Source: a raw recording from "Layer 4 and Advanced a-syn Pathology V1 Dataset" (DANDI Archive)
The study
Alpha-synuclein preformed fibrils, which seed Lewy-like aggregates, were injected into mouse primary visual cortex (V1), and neuronal calcium was imaged there in vivo: layer 4 at 3-6 months after injection, and another mouse line at a later stage.

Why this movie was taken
It is one of many runs collected to follow V1 activity; nobody chose it for what it shows, and it may be uneventful. It is a spontaneous activity run in live Scnn1a-Cre:GCaMP8s mouse 1160, 6 months after injection; the file does not say whether this mouse got fibrils or was a control. Two-photon imaging of GCaMP8s, mainly in layer 4 excitatory neurons; it brightens when they fire and does not label aggregates. Left: fluorescence, fixed contrast. Right: dF/F of the same field against each pixel's 30th percentile in this clip, black 0% to white +56%; fine speckle is noise, embossed edges are tissue motion. Raw frames 415-1014 of 3000 at 10 Hz, 4 averaged per frame: 150 frames, 0-59.6 s, so brief events are blurred. Frames rigidly aligned (shifts up to 4 px) and smoothed; bleaching not corrected. Scale not recorded; view may be rotated or mirrored.

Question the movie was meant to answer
What spontaneous calcium activity, if any, occurs in this field, where and when?

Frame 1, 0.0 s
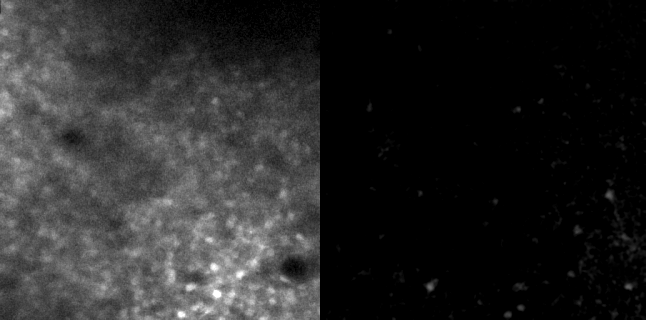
The excitatory neurons of layer 4 are the main cortical recipients of visual thalamic input. They amplify it through recurrent connections, under local inhibition, and pass it mostly to layer 2/3. Without a stimulus they still fire, typically sparsely, driven by thalamic input, network fluctuations and arousal. Each burst of spikes opens voltage-gated calcium channels, and GCaMP8s brightens as it binds the incoming calcium, then dims over hundreds of milliseconds or longer as calcium is cleared. This run asks which cells do so spontaneously, and whether they act singly or together. Aggregates are unlabelled and the mouse's treatment is unknown, so activity here cannot be assigned to pathology.

At this moment the network is largely quiet. Only scattered, soma-sized spots rise weakly above baseline, mostly in the half of the field around the brightest cells, and one seems to continue into a thin process, possibly a dendrite. The compact bright somata beside the large dark round gap may hold more indicator or more resting calcium; one frame cannot separate these. Blurred fluorescence between them probably comes from neuropil and out-of-focus cells. The dark round gaps are probably blood vessels, which exclude GCaMP, and the dim margin probably lies beneath a surface vessel or outside good expression.

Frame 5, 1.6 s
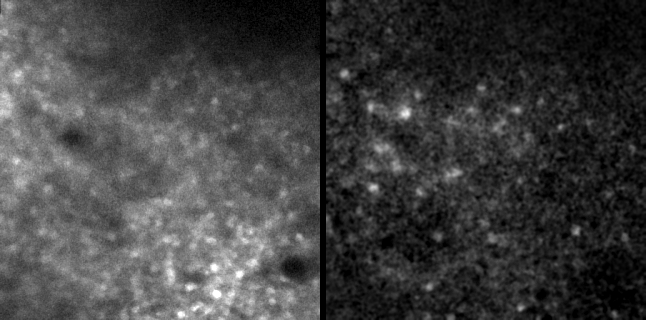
A loose group of layer 4 neurons is now becoming active around the smaller presumed vessel, in the half of the field away from the brightest cells. The cells do not start together. One soma near the edge of the imaged field rises first, by 0.8 s, and is dimming by 1.6 s. By then a soma beside that vessel has brightened abruptly, along with roughly ten weaker neighbours and a diffuse haze that is probably neuropil. This staggered, local recruitment could reflect shared thalamic or recurrent input, though 0.4 s averages cannot show who drives whom.

The cell with the thin process, active at the start, has faded over about a second, as expected when firing stops and calcium is cleared. The brightest somata beside the large vessel barely change, which fits steady high indicator or sustained calcium rather than new bursts. The faint field-wide rise after the first frame reaches even the dim margin, so it may be partly a motion or brightness shift.

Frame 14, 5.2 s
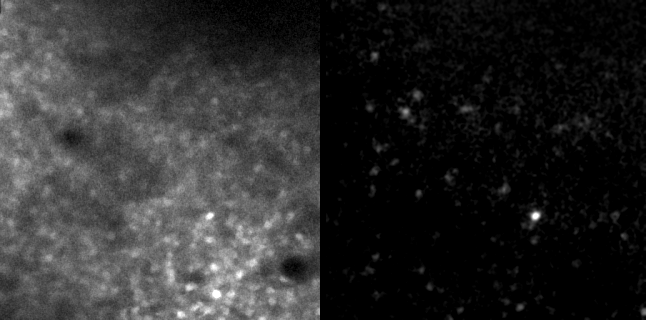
The layer 4 network has passed from a loose, shared bout of activity to strong firing in a single cell. Recruitment spread by 2.4 s, when several somata between the smaller vessel and the brightest cluster rose together with the neuropil haze. This fits a brief increase in shared input, though each cell kept its own timing: one near the smaller vessel peaked only around 3.2 s, as others faded. The soma beside that vessel stayed raised for over 3 s, longer than one brief GCaMP8s transient should last, so it probably fired repeatedly.

By 4.8 s most of the group had dimmed, and a previously inconspicuous soma at the edge of the bright cluster switched on, staying bright at 5.2 s. It stands out in raw fluorescence too, so it is probably a real spike burst, without comparable activity in its neighbours. The abrupt field-wide darkening at 5.2 s may combine falling neuropil activity with a slight focus or brightness shift, so it is not clear evidence of network silencing.

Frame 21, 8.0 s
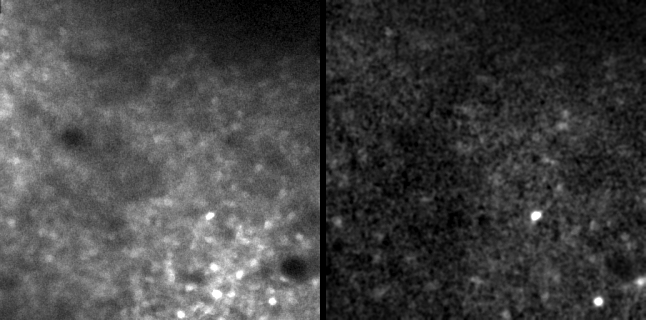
Layer 4 activity is now concentrated in a few persistently active neurons rather than a shared bout. The soma at the edge of the bright cluster has stayed strongly raised from 4.8 to 8.0 s, too long for one brief GCaMP8s transient. Repeated firing is the likeliest cause, though slow calcium clearance is possible and the display ceiling may hide separate bursts. A faint extension beside it, clearest at 6.0 s and gone by 7.2 s, could be a proximal dendrite or a weakly active neighbour.

A second soma, near the large presumed vessel, switched on by 6.4 s and remains bright, while the group around the smaller vessel has faded. At 8.0 s a compact signal also brightens at the edge of the field beside the large vessel. These staggered onsets suggest individual drive, not one synchronous event.

The background rises and falls within 0.4 s, even in the dim margin, so the darkening at 5.2 s was probably mostly a focus or brightness shift rather than falling neuropil activity.

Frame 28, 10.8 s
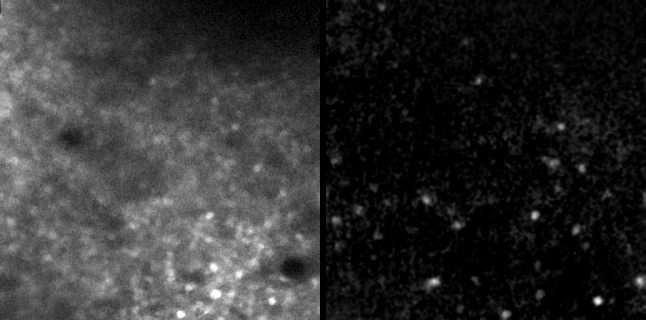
Layer 4 activity has broadened again into a loose bout among scattered cells, while the longest-active neuron winds down. From 8.4 to 9.6 s, weak somata and a diffuse haze, probably neuropil, rise on the smaller vessel's side of the field. Individual cells peak at different times, including one at the edge of the field near 9.6 s. By 10.4 s that side has mostly faded, and three somata between the smaller vessel and the brightest cluster have brightened. This suggests loosely shared drive with cell-specific timing; the shift in location is not enough to show a travelling wave.

The soma at the cluster's edge dims gradually from about 10.0 s, in raw fluorescence too, ending over 5 s of elevation. Its firing has probably slowed, letting calcium be cleared. The soma near the large vessel stays strongly raised, so the two are not locked together.

The abrupt field-wide darkening at 10.0 s probably includes a focus or brightness shift, which also makes the remaining somata stand out more.

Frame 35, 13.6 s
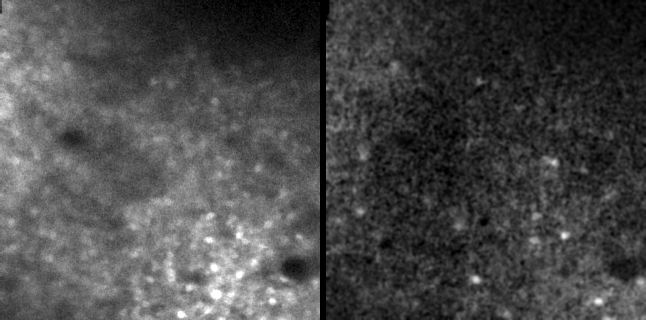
Layer 4 is handing activity from one small set of neurons to another, with cells switching on and off individually. The soma at the edge of the bright cluster keeps dimming and is almost at baseline by 12.8 s, as expected when firing slows and calcium is cleared. The soma near the large vessel dips at 11.6-12.0 s, then recovers modestly by 12.8-13.2 s. Its long elevation therefore includes at least two episodes, probably separate spike bursts rather than one slow decay.

A quiet neuron inside the bright cluster switches on at 13.2 s and is stronger at 13.6 s, in raw fluorescence too, when a weaker neighbour joins it. Another soma, farther from the large vessel, brightens at 12.0 s, dips, and returns by 13.2 s. This clustered late timing hints at shared input.

The haze also rises at 13.2-13.6 s, but the faint light within both presumed vessels and in the dim margin rises by the same 10% or so as the rest of the field. That even rise suggests a general brightness change more than local neuropil activity, though light from out-of-focus neuropil could contribute.

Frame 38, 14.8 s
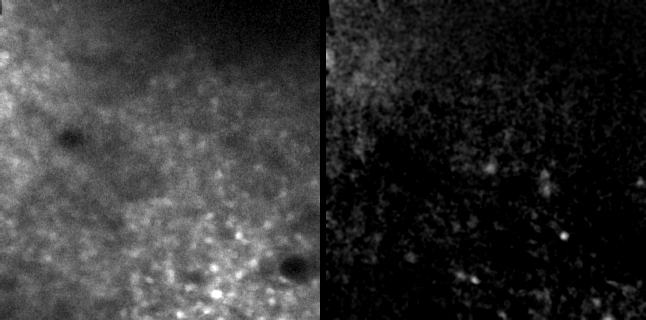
Layer 4 has returned to sparse activity, with a few neurons firing on while others drop out. The neuron inside the bright cluster that switched on at 13.2 s stays strongly raised, standing out as the field darkens, so it is probably still firing repeatedly. By contrast, the soma near the large vessel drops sharply at 14.0 s and is only weakly raised at 14.8 s, in raw fluorescence too, consistent with its second burst ending and calcium being cleared. The soma farther from that vessel dims but remains active, and a weak neighbour lies beside it at 14.8 s.

Toward the smaller vessel, one soma fades after 13.6 s while two adjacent patches beside it strengthen by 14.8 s, when another soma nearby also brightens. These may be neighbouring cells taking their turn under local input, though a focus change could contribute.

The glow beside the large vessel at 14.0 s collapses within 0.4 s, leaving streaked edges. This favours tissue movement there over a burst of local neuropil activity.

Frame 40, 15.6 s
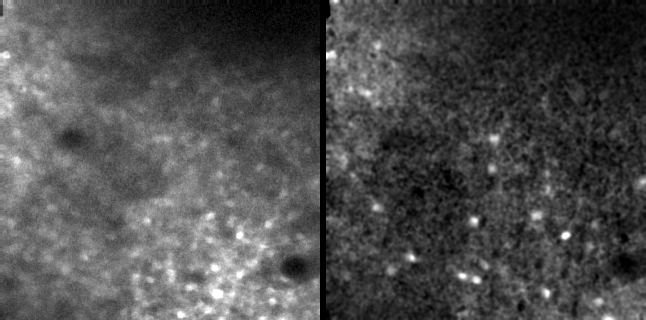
Layer 4 has shifted from a few independently active cells to a broad, near-simultaneous recruitment, with about a dozen neurons raised across much of the field within 0.8 s, about as many as in the bout near 2-3 s. By 15.2 s, several previously quiet or weak somata are rising between the bright cluster and the smaller vessel, together with the cluster-edge soma that fired from 4.8 s. Most are stronger by 15.6 s, when further cells join, including some beyond the smaller vessel. Several also stand out in raw fluorescence, so they are probably real spike bursts.

Such scattered cells rising together suggest a shared increase in thalamic or recurrent input, perhaps with arousal, though neither was measured. The pair farther from the large vessel strengthens and the soma near that vessel begins to recover, as if the same drive added to their firing. The neuron inside the bright cluster stays active but gains nothing over its surroundings.

The field-wide rise at 15.6 s may include a focus or brightness shift, but it cannot explain everything: new somata appeared before it, and the two adjacent patches weakened through it.

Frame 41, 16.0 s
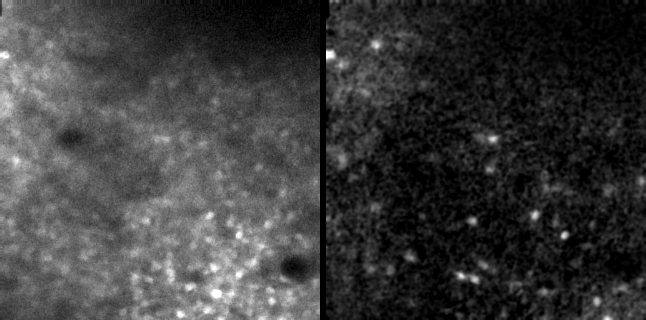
The broad recruitment in layer 4 is already breaking up into cell-specific activity: most of the recruited neurons are still raised, but they no longer change together. Two somata beyond the smaller vessel, one at the edge of the field, brighten while the field around them darkens, so they are probably still firing. A soma between the bright cluster and the smaller vessel nearly fades out, and another at the cluster's margin drops sharply, consistent with brief bursts ending. The neuron inside the bright cluster and the pair farther from the large vessel nearly hold their level relative to their surroundings, so their weaker appearance is mostly the common dimming. A third, faint soma beside that pair also holds its level.

This pattern suggests a short shared increase in input that each cell follows for a different time. The darkening reaches the dim margin and the somata shift slightly, so focus or tissue movement probably explains part of the common dimming; it cannot explain the opposite changes, and it does not show that neuropil input stopped.

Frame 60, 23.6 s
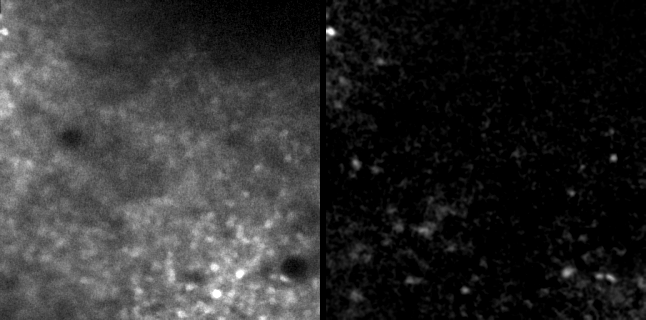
Layer 4 enters its broadest bout so far, and many of its cells then stay active for seconds. The earlier cells end first: the neuron inside the bright cluster and the soma near the large vessel, which had briefly brightened again at 16.4 s, both fade by about 18 s. The faint soma beside the pair farther from that vessel instead strengthens at 16.8-17.2 s, then fades by about 20 s.

A small isolated soma far from the smaller vessel switches on at 16.8 s and climbs in steps to a peak near 20.4 s, which fits accumulating spikes. One of the habitually bright somata joins by 18.4 s. Then, at 19.2-19.6 s, a burst of recruitment across the field roughly triples the number of clearly raised cells, from about 5 to 17. One at the edge of the field and one against the large vessel are among the strongest. The finer tissue structure stays matched through this step, so a change of focal plane is unlikely to have produced it. It fits a strong shared input, with arousal a possible but unmeasured cause.

Several stay raised through 22.4 s, in raw fluorescence too for the brightest, suggesting repeated firing. By 23.6 s most are weaker but not silent, and field-wide darkening exaggerates the decline.

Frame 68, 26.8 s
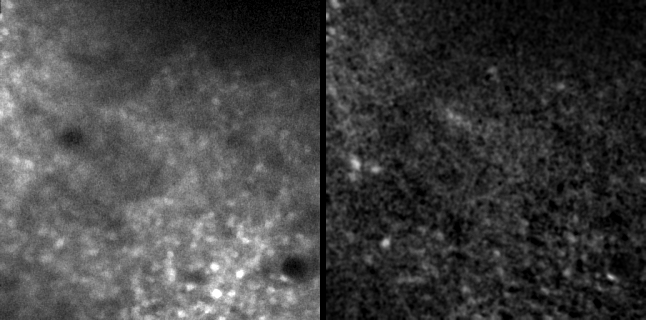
Layer 4 is again handing activity over, with the earlier set of neurons declining as a small group on the smaller vessel's side takes over. The soma at the edge of the field beside the dim margin, still strong at 23.6-24.0 s, is faint by 26.8 s even though the field has brightened, so its firing has probably slowed and calcium is being cleared. The isolated soma far from the smaller vessel and one in the bright cluster also fade, while activity persists against the large vessel.

From 25.6 s, two adjacent somata near the smaller vessel strengthen together, and another farther from it brightens by 26.4 s. The adjacent pair were already weakly active at 23.6 s, so this is probably renewed firing under shared local input. An elongated, diffuse patch toward the dim margin could be neuropil or out-of-focus cells.

The near-total loss of signal at 24.8-25.2 s dims the whole field in raw fluorescence, so it probably reflects a focus or brightness shift, not network silence.

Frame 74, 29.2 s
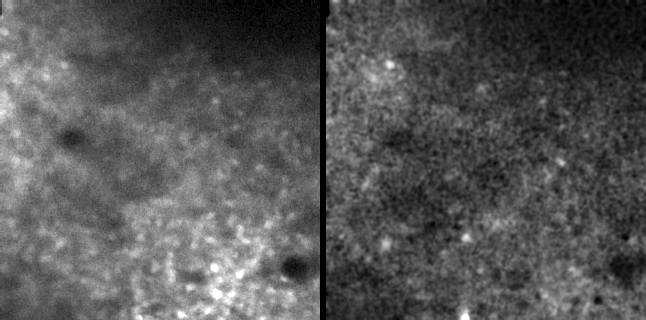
Layer 4 activity spread from a small local group to a wider set of neurons, which is now giving way to different cells. The adjacent somata near the smaller vessel stay raised from 26.8 to 28.4 s, probably through repeated firing, and another soma beside them joins by 28.0 s. Others rise from 27.6 s: one in mid-field, one toward the dim margin, and one close to the vessel by 28.4 s. They strengthen while the field darkens, so a general brightness shift cannot produce them. Their overlapping but staggered timing fits shared local input acting on cells with different thresholds.

By 29.2 s most of these cells have faded into a brighter background, as expected when bursts end. A soma beyond the smaller vessel, toward the edge of the field, switches on within 0.4 s, in raw fluorescence too, amid a diffuse glow that may be local neuropil. Two others brighten toward the bright cluster; the one cut by the field's edge could partly reflect movement. The wider haze mixes possible neuropil activity with a focus or brightness shift.

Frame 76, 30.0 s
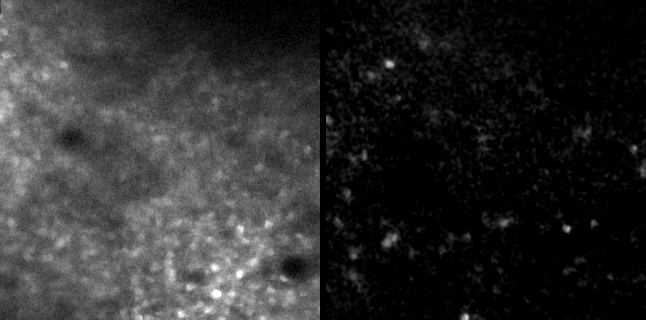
Layer 4 is swapping individual neurons in and out within fractions of a second, while a few keep their calcium raised. At the margin of the bright cluster, toward the large vessel, a soma switches on by 29.6 s, in raw fluorescence too, with a weaker neighbour beside it. Both rise as the field darkens, so they are probably starting spike bursts, perhaps under shared local input. The mid-field soma bright at 29.2 s fades sharply over the same step, as expected after a short burst, while a patch beside it strengthens.

The soma beyond the smaller vessel, toward the edge of the field, strengthens further at 29.6 s although its surrounding glow collapses, which weakens the idea that the glow was neuropil activity accompanying its burst. The field-edge soma cut by the border also persists, making a real transient more likely there than a momentary movement artefact.

By 30.0 s, these active cells remain but weaken together as even the dim margin darkens. A focus or brightness shift probably accounts for much of that loss, so it does not show the network falling silent.

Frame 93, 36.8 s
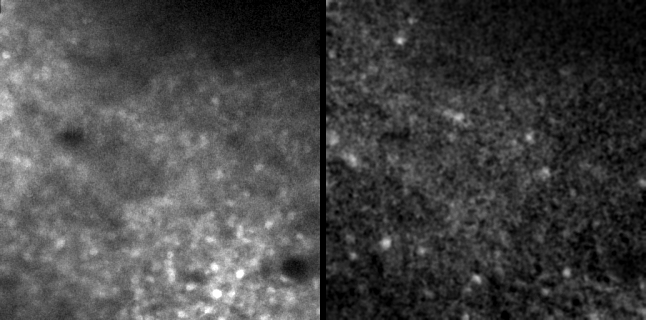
Layer 4 shifts from scattered weak activity to strong firing in a few neurons around the bright cluster. By 32.4 s one soma at the cluster's margin toward the smaller vessel, one of the habitually bright somata near the large vessel and an isolated mid-field soma have all risen strongly. They remain raised for about 2 s while much of the field stays dark, so repeated spikes are likely; two of them also stand out in raw fluorescence, where the habitually bright one is already at the display ceiling. That soma shows that high resting brightness does not exclude fresh bursts.

Their onsets fall within about 0.8 s, which suggests shared input, but they outlast it differently: the mid-field cell is weakening by 34.4 s, while the other two decline by 35.6 s, as expected when calcium is cleared. A neighbour of the mid-field soma switches on by 35.6 s and persists. The soma beyond the smaller vessel, active since 29.2 s, also fades.

At 36.8 s haze fills the field, with elongated patches between the smaller vessel and the dim margin. The vessel keeps its usual shape and the fine structure stays in register, so tissue movement is not clearly shown; neuropil, out-of-focus processes or a brightness change could each contribute.

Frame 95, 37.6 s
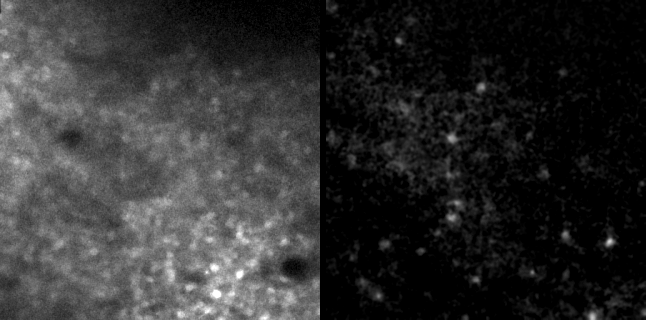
Layer 4 is passing activity to a new, spatially scattered set of neurons. By 37.2 s a soma between the smaller vessel and mid-field, an adjacent pair nearer the bright cluster, and cells at the cluster's margin and beside the large vessel are rising, with another faintly visible toward the dim margin. Most stand out more strongly by 37.6 s although the field darkens, so they are probably starting spike bursts. Their near-shared onset fits a brief common input, though 0.4 s averages cannot show whether it is thalamic or recurrent.

The earlier active cells, including the soma on the far side of the cluster and the mid-field ones, fade, partly through calcium clearance and partly through the general dimming. The elongated patch toward the dim margin has gone too, after less than a second, which would fit a brief neuropil or out-of-focus signal. A faint haze persists around the new somata while the dim margin goes dark; local neuropil activity could contribute, but uneven focus is possible.

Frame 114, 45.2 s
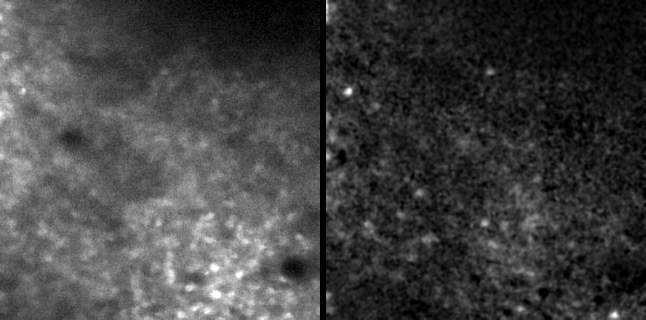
Layer 4 keeps turning over its active neurons, and the set recruited at 37.6 s winds down at different rates. The soma beside the large vessel fades by 39.6 s but rises again briefly near 40.0 and 43.2 s, so it probably fires several separate bursts. The one between the smaller vessel and mid-field is faint by 42.8 s. The adjacent pair lasts longer: one cell stays raised to 40.0 s while a touching neighbour joins, and both are weak by 42.8 s.

New cells switch on meanwhile. One at the field's corner rises by 38.4 s and decays over about 5 s, and another beside the smaller vessel is bright at 40.0-40.4 s. A new mid-field soma appears by 38.8 s and remains visible through 45.2 s, too long for one brief transient, so it probably fires repeatedly. Another, on the cluster side of the pair, starts by 40.0 s, peaks near 41.6 s, then persists weakly. Beyond the smaller vessel, toward the edge of the field, a soma barely raised at 42.8 s is strong by 44.0 s and at 45.2 s, in raw fluorescence too, despite the background swinging from dark to hazy. That local onset is probably a spike burst. The late haze near the cluster, with dark embossed spots, more likely reflects tissue or focus movement than a neuropil wave.

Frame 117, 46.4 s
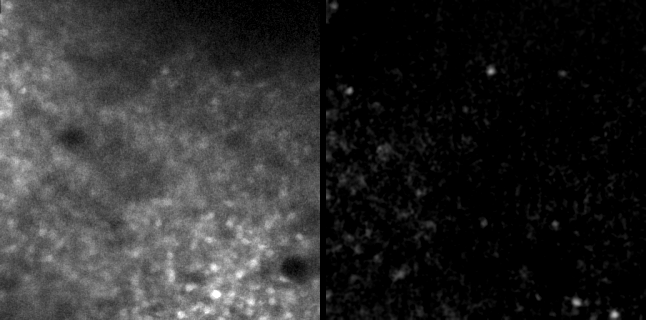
Layer 4 is back to sparse firing, with a few neurons active on their own schedules. The soma toward the field's edge beyond the smaller vessel, strong at 45.2 s, declines stepwise but is still raised at 46.4 s, as expected when firing slows and calcium is cleared. A soma toward the dim margin, already weakly raised, instead brightens by 46.4 s and also stands out in raw fluorescence, so it has probably fired again. A weaker cell farther along that margin, raised on and off since about 37 s, is faintly visible again from 45.6 s.

Near the large vessel, a soma at the bright cluster's margin strengthens by 46.0 s and joins one at the field's edge that stays bright throughout. A mid-field soma holds to 46.0 s, then weakens as another on its cluster side emerges. These rises oppose the field-wide darkening, so they are probably separate spike bursts.

The haze near the cluster collapses within about a second and the dim margin darkens too, which fits a focus or brightness shift, though falling neuropil activity could contribute.

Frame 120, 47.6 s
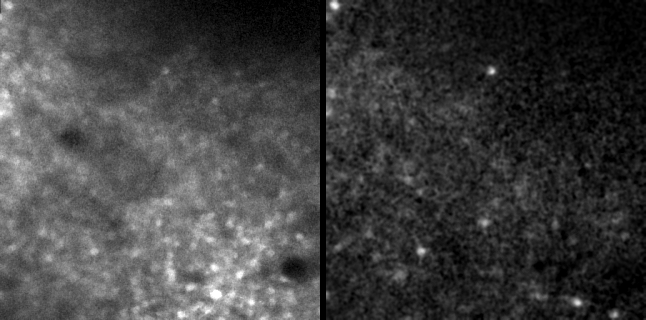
Layer 4 is again exchanging active neurons singly, with new cells switching on while one neuron keeps its calcium raised. The soma toward the dim margin stays strong throughout, despite the background falling at 46.8 s and then rising, so it is probably still firing. The soma beyond the smaller vessel, toward the field's edge, completes its stepwise decline by 47.6 s, consistent with calcium clearance after its spike bursts.

Between the smaller vessel and the bright cluster, a soma peaks at 47.2 s beside a weaker neighbour, then fades. By 47.6 s a previously quiet soma farther from the vessel switches on within 0.4 s, in raw fluorescence too, and a mid-field cell that had nearly vanished returns. The cell at the field's corner, active at 38-43 s, also brightens again; its fixed position and slow earlier decay favour a real second burst over movement. These near-coincident onsets hint at shared drive.

The cluster-margin soma recovers after a dip while the field-edge cell beside it weakens. The haze reaches even the dim margin, so it probably includes a focus or brightness shift.

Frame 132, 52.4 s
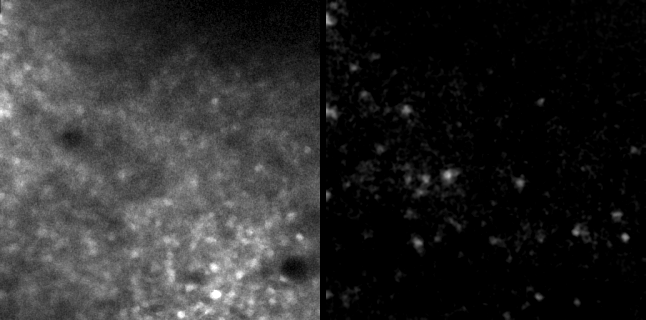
Layer 4 moves from dwindling single-cell activity to a new local group near the smaller vessel. The soma toward the dim margin fades over about 2 s, and the cell that switched on at 47.6 s also declines, as expected when firing slows and calcium is cleared. A soma beyond the smaller vessel, near the field's edge, is raised by 48.4 s but weakens by 50.0 s. The corner soma brightens again at 49.2 s and decays gradually until about 51 s, which fits further spikes followed by calcium clearance.

By 50.8 s one soma on the dim-margin side of mid-field and another beside the large vessel have brightened, in raw fluorescence too; the first is weaker by 52.4 s without returning to baseline, while the second persists. By 51.6 s a soma between the smaller vessel and mid-field is strongly raised, with weaker neighbours toward the vessel. These stay visible at 52.4 s, when others also stand out, although the whole field darkens. This clustering fits shared local input, while the darkening probably reflects a focus or brightness shift.

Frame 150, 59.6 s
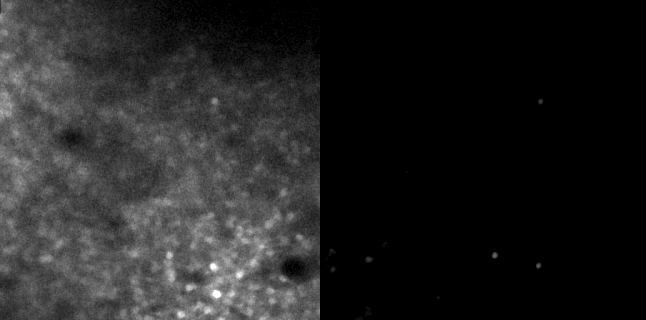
Layer 4 replaces the group near the smaller vessel with a wider, longer-lasting bout. The earlier group has mostly faded by 53.6 s, as expected when firing slows and calcium is cleared. The isolated soma toward the dim margin, weakly raised since 50.8 s, strengthens again by 54.8 s and stays raised to the end. By 56.0 s a soma at the bright cluster's margin, one of the habitually bright somata and an adjacent pair far from both vessels are all strongly raised, several in raw fluorescence too. The cluster-margin cell is the one that fired strongly at 32-34 s, so the same neuron can rejoin a later bout with partly different partners. Their near-shared onset at 55.6-56.0 s, with about a dozen cells raised, fits a common input, thalamic or recurrent.

They then diverge: the pair and the habitually bright soma weaken by 58.4 s, while the cluster-margin cell stays strong for over 2 s, probably through repeated spikes. Diffuse patches around the cells at 56.0-57.2 s leave the dim margin dark, so local neuropil may contribute, though uneven focus is possible.

At 59.6 s the whole field darkens, probably a focus or brightness shift. These same cells still exceed baseline, so the network has not fallen silent.

